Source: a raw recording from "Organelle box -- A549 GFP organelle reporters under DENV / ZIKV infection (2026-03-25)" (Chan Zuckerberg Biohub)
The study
Live A549 human lung adenocarcinoma cells, each well carrying one GFP-tagged organelle marker, are imaged in 3D every 6 h on a spinning-disk confocal, in two uninfected wells, one dengue-virus well and one Zika-virus well.

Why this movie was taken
It is one field of many in a systematic collection of organelle reporters with and without virus, and was not chosen for what it shows. This field is from dengue well C1. Left panel: GFP-tagged NPM1, a nucleolus marker, as the archive's maximum projection, which may not span the whole cell depth; gamma 0.7, fixed contrast, reduced in size, and the brightest parts can saturate. Right panel: label-free phase of the same field, one plane, reconstructed from brightfield. 0.353 µm per pixel. Only 4 frames, at 0, 6, 12 and 18 h after the first; filming began a few hours after virus was added, dose not given. No channel reports which cells are infected. Cells can move, divide or detach unseen between frames. Bleaching, drift and focus are not corrected. Fields of one well may overlap and are not independent replicates.

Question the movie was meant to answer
Do the NPM1-GFP signal, the nuclei, or the shape and number of cells change over 18 h in a dengue-virus well, and if so, how does this compare with uninfected and Zika wells?

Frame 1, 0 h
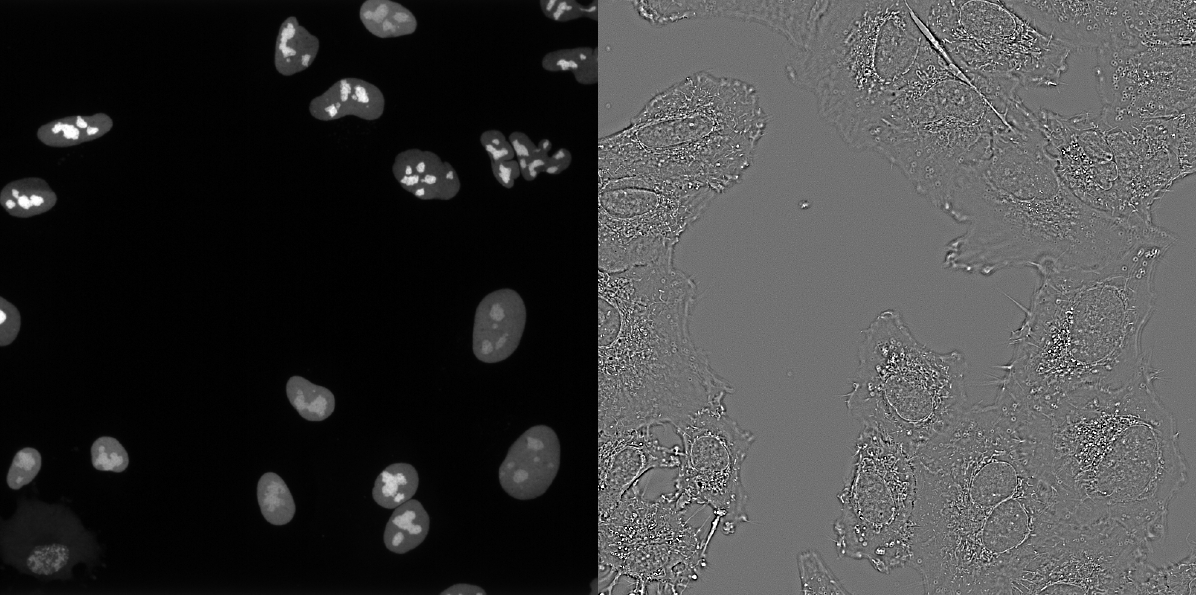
NPM1 is an abundant protein of the granular component, the outer nucleolar region where ribosomal subunits are assembled. It exchanges continuously between nucleolus and nucleoplasm, so the GFP reports both nucleolar shape and how NPM1 is partitioned; it does not measure ribosome production directly. Dengue virus copies its RNA on ER membranes in the cytoplasm, but in other work its capsid protein also enters nuclei and nucleoli (PMC8709865). The experiment therefore asks whether infection redistributes NPM1 or alters nuclei and cell survival.

At this first time point, a few hours after virus was added, most cells are flat, well spread and in interphase, forming loose groups around open substrate. Their nuclei hold several irregular, often fused-looking nucleoli over a weaker nucleoplasmic pool. Cells already differ: some concentrate NPM1 strongly, while two large nuclei have small, weakly contrasted nucleoli, perhaps reflecting expression level, ploidy or nucleolar activity. One nucleus is deeply lobed or fragmented, and two closely apposed nuclei may belong to recent daughters or a binucleate cell. One cell near a corner has faint NPM1 throughout its cytoplasm and a small nucleus, about 125 µm², speckled with NPM1. It has probably just divided and is drawing NPM1 back into prenucleolar bodies; pairs of compact cells in the uninfected wells look the same, although damage is not excluded. None of this variation can yet be assigned to dengue.

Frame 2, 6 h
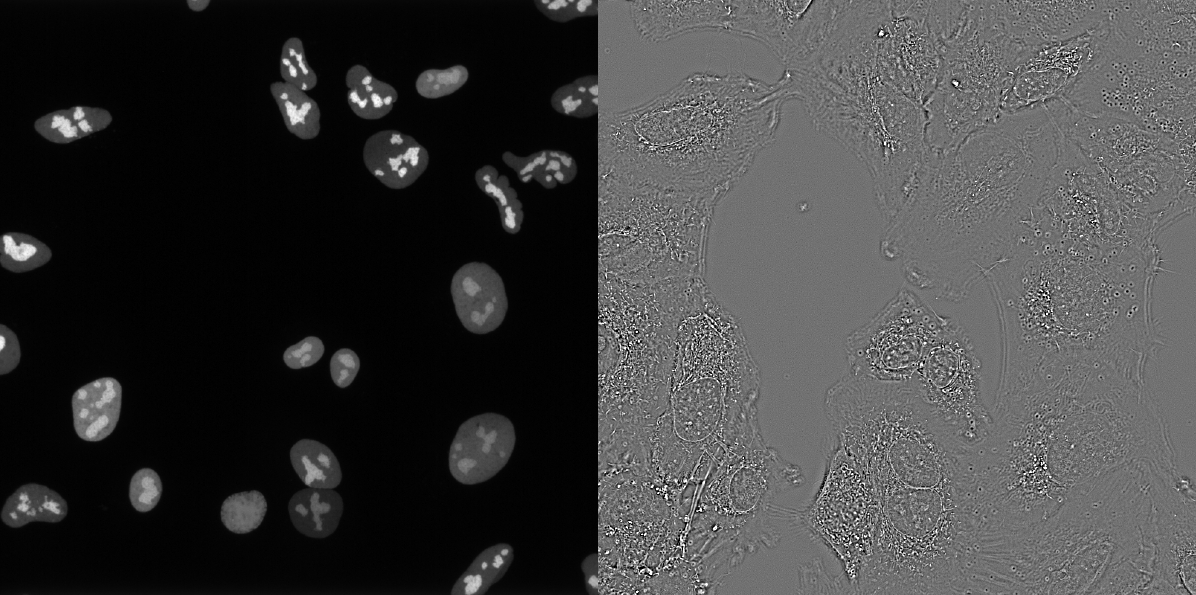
The population is still dividing and migrating, with no field-wide nucleolar collapse or cell loss. Beside the open substrate, one cell has probably divided: where it had a single nucleus of about 195 µm² there are now two nuclei of about 115–120 µm², similarly labelled, in two compact, neighbouring cells. Both already hold nucleoli, so NPM1 would have returned to rebuilt nucleoli after mitosis.

Nearby, what is probably the weakly contrasted nucleus seen earlier now has no distinct nucleoli. NPM1 fills it diffusely, with small dark gaps near its edge, while the cell has become narrower and granular. Prophase fits best: nucleoli disassemble and condensing chromosomes exclude the free NPM1. Nucleolar stress or infection could also disperse it.

The two apposed nuclei, nearly equal in NPM1 before, now differ: one carries only about half the other's mean signal, in nucleoplasm and nucleoli alike, yet its nucleoli persist. Unequal import, or leakage from one nucleus, could do this within a shared cytoplasm; alternatively they are two cells.

The lobed nucleus now appears as two separate, misshapen nuclei with intact nucleoli, so it was not simply breaking up in a dying cell. No cell now shows cytoplasmic NPM1. The one that did may have finished rebuilding its nucleus, moved or detached. Nothing here is specific to dengue.

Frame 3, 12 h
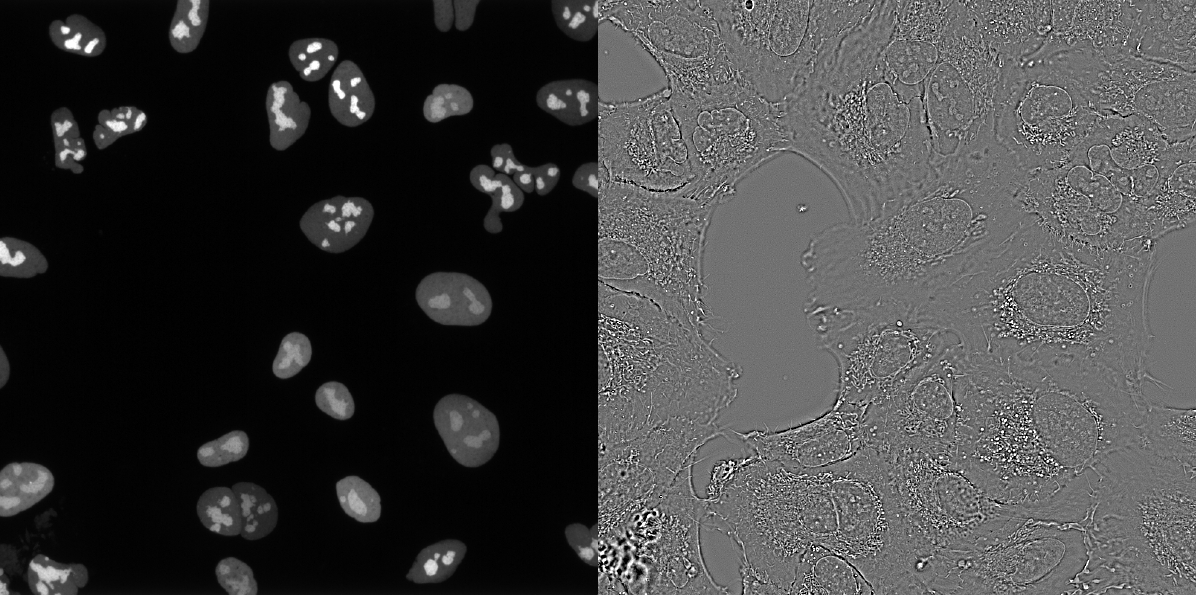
The population keeps growing and spreading, with nucleoli intact. More nuclei are in view, and cells have advanced over much of the lower open substrate. The two daughters have moved apart, flattened and enlarged their nuclei, to about 145 and 170 µm², as expected in early interphase. No nucleus lying wholly in view now shows diffuse NPM1; two lobes without nucleoli at the upper edge are cut off, so their nucleus cannot be judged. The dispersed state nearby was therefore probably transient, which favours prophase. Several compact nuclei there could be that cell's daughters, but 6 h gaps prevent pairing them. At the upper left, two misshapen nuclei in neighbouring cells replace one elongated nucleus, probably another division.

The closely apposed nuclei have moved and turned together within what looks like one cell, supporting a binucleate cell, and one is still the paler. The misshapen pair is more deeply lobed, yet nucleoli persist in the lobes; earlier faulty mitosis or a weak lamina could explain this.

In the lower left corner, coarse, high-contrast granules coincide with faint, patchy NPM1 outside intact nuclei, probably a dying cell or its remains. One such case cannot be attributed to dengue without comparison wells.

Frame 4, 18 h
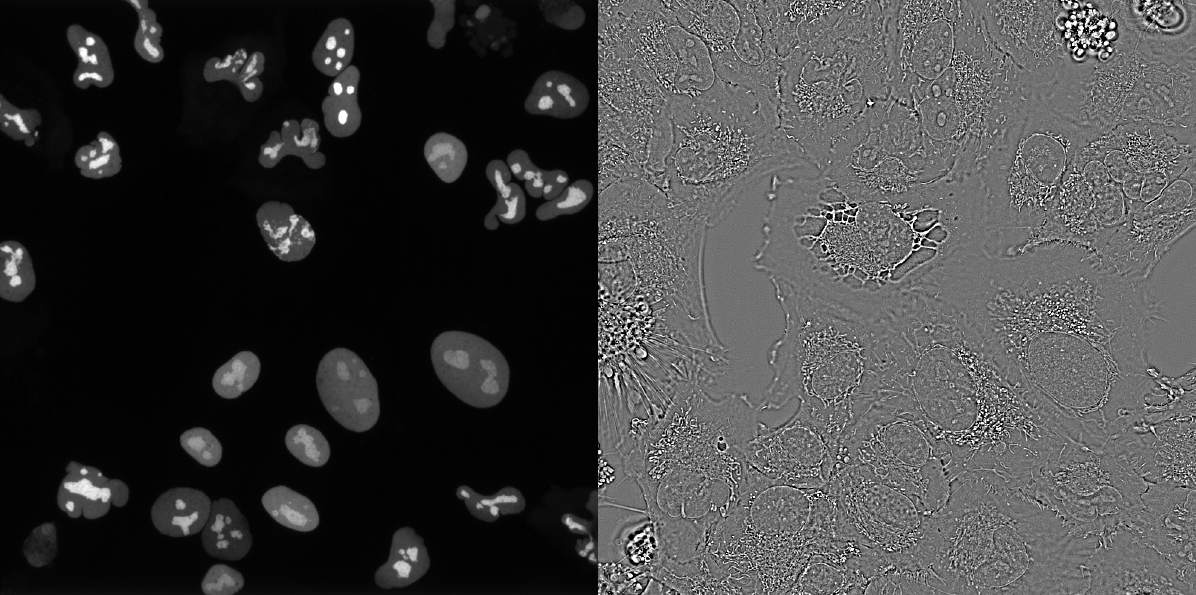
Injury has become more evident over this interval, while much of the population stays healthy. At least four cells, all with curved or lobed nuclei, now have faint NPM1 throughout their cytoplasm. None of them is small and compact like a new daughter cell, so a leaky nuclear envelope or altered import is plausible, although abnormal mitotic exit remains possible. Two are neighbours near the top, with fragmented nucleoli; each nucleus, about 240–270 µm², is as large as undivided nuclei nearby, which argues against a fresh division.

The cell beside the open substrate, probably the one that held several compact nucleoli at 12 h, now has large, sharply bordered compartments around a smaller nucleus. Its NPM1 has broken into ragged strands and specks rather than dispersing evenly, unlike the presumed prophase cell. Swollen ER or endosomes would fit, with nucleolar stress alongside, but the cell remains spread.

Rounded, coarsely granular bodies with little NPM1 at the upper right, lower left and left margin, the last trailing retraction fibres, are probably dying cells. Meanwhile, the lower group keeps smooth nuclei and intact nucleoli, the two largest nuclei have expanded, one by about a third, and cells have further narrowed the gap.

Such patchy damage could reflect uneven infection, but no marker shows which cells are infected, so dengue cannot be assigned as the cause.

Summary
NPM1 moves continuously between the nucleolus and nucleoplasm, so its GFP signal reports nucleolar organisation rather than ribosome output. At 0 h most cells were in interphase, with several irregular nucleoli each and marked cell-to-cell differences in NPM1; one speckled nucleus with cytoplasmic NPM1 had probably just left mitosis. By 6 h one cell had probably divided into two daughters with re-formed nucleoli. Another had diffuse NPM1, best explained by prophase, and no whole nucleus in view was diffuse at 12 h. From 0 to 12 h the nuclei in view rose from about 20 to about 30, counting those cut by the edge, through division, migration or both, then stayed near 30. Open substrate shrank from about a quarter of the field to about a twentieth. A probable dying cell appeared at 12 h. By 18 h several more nuclei were curved or lobed, at least four such cells had faint cytoplasmic NPM1, one cell was heavily vacuolated with NPM1 in ragged strands, and rounded granular bodies suggested further deaths. Many neighbours kept smooth nuclei and intact nucleoli, so the change was patchy and mostly late.

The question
Partly answered. NPM1 showed no field-wide loss or dispersal. It changed in single cells at 18 h: ragged nucleoli in the vacuolated cell, and fragmented nucleoli with cytoplasmic leakage in curved nuclei. Strongly indented nuclei (solidity below 0.90, whole nuclei only) numbered 2 of 13, 3 of 13, 1 of 17 and 7 of 17 at 0, 6, 12 and 18 h. At 18 h, one field from each uninfected well had 1 of 14 and 1 of 20; a second dengue field had 4 of 20, and two Zika fields 8 of 25 and 5 of 18. With a looser cut-off (0.93) the uninfected fields had 6 of 14 and 4 of 20, overlapping the virus fields, because mild lobing is normal here. Granular dying bodies were clear at 18 h in both dengue and both Zika fields but not in the two uninfected ones. Cells filled both types of field. In the uninfected fields, cytoplasmic NPM1 appeared in mitotic or probably newly divided cells and was absent at 18 h; one Zika field had two neighbouring cells with cytoplasmic NPM1 and fragmented nucleoli at 18 h. The late damage therefore fits a virus effect, shared with Zika rather than specific to dengue, but it rests on few fields, one well per virus and no infection marker. Brightness trends are unreliable because of saturation, projection and uncorrected bleaching.

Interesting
1. At 18 h, two curved nuclei near the top seem to cup rounded, granular cytoplasm. In other cells, Zika gathers the ER into a compartment that bends the nucleus into a bean shape by 24 h, and dengue builds similar compartments more slowly (PMC8699624). A centrosomal organelle cluster or faulty mitosis could do the same. Confidence is moderate for the shape and low for the cause. Test by staining dsRNA or NS3, tubulin and lamin, and scoring nuclear curvature blind across wells.

2. Those two cells and at least two others with lobed nuclei have NPM1 in the cytoplasm at 18 h. Envelope rupture, altered import or abnormal mitotic exit could each explain it. Confidence is high for the signal and low for the cause. Test with an import reporter, lamin and imaging every 10–15 minutes.

3. Vacuolation and NPM1 fragmentation occur together in one cell that is still spread at 18 h. This could be ER or endosomal swelling with nucleolar stress before death, but it is one cell and the order is unknown. Test with ER and endosome markers and a death dye.

4. The paired nuclei stay together at every frame, probably as one binucleate cell, yet one falls to about half the other's NPM1 by 6 h and stays paler. A membrane label and an import reporter would show whether they share a cytoplasm.

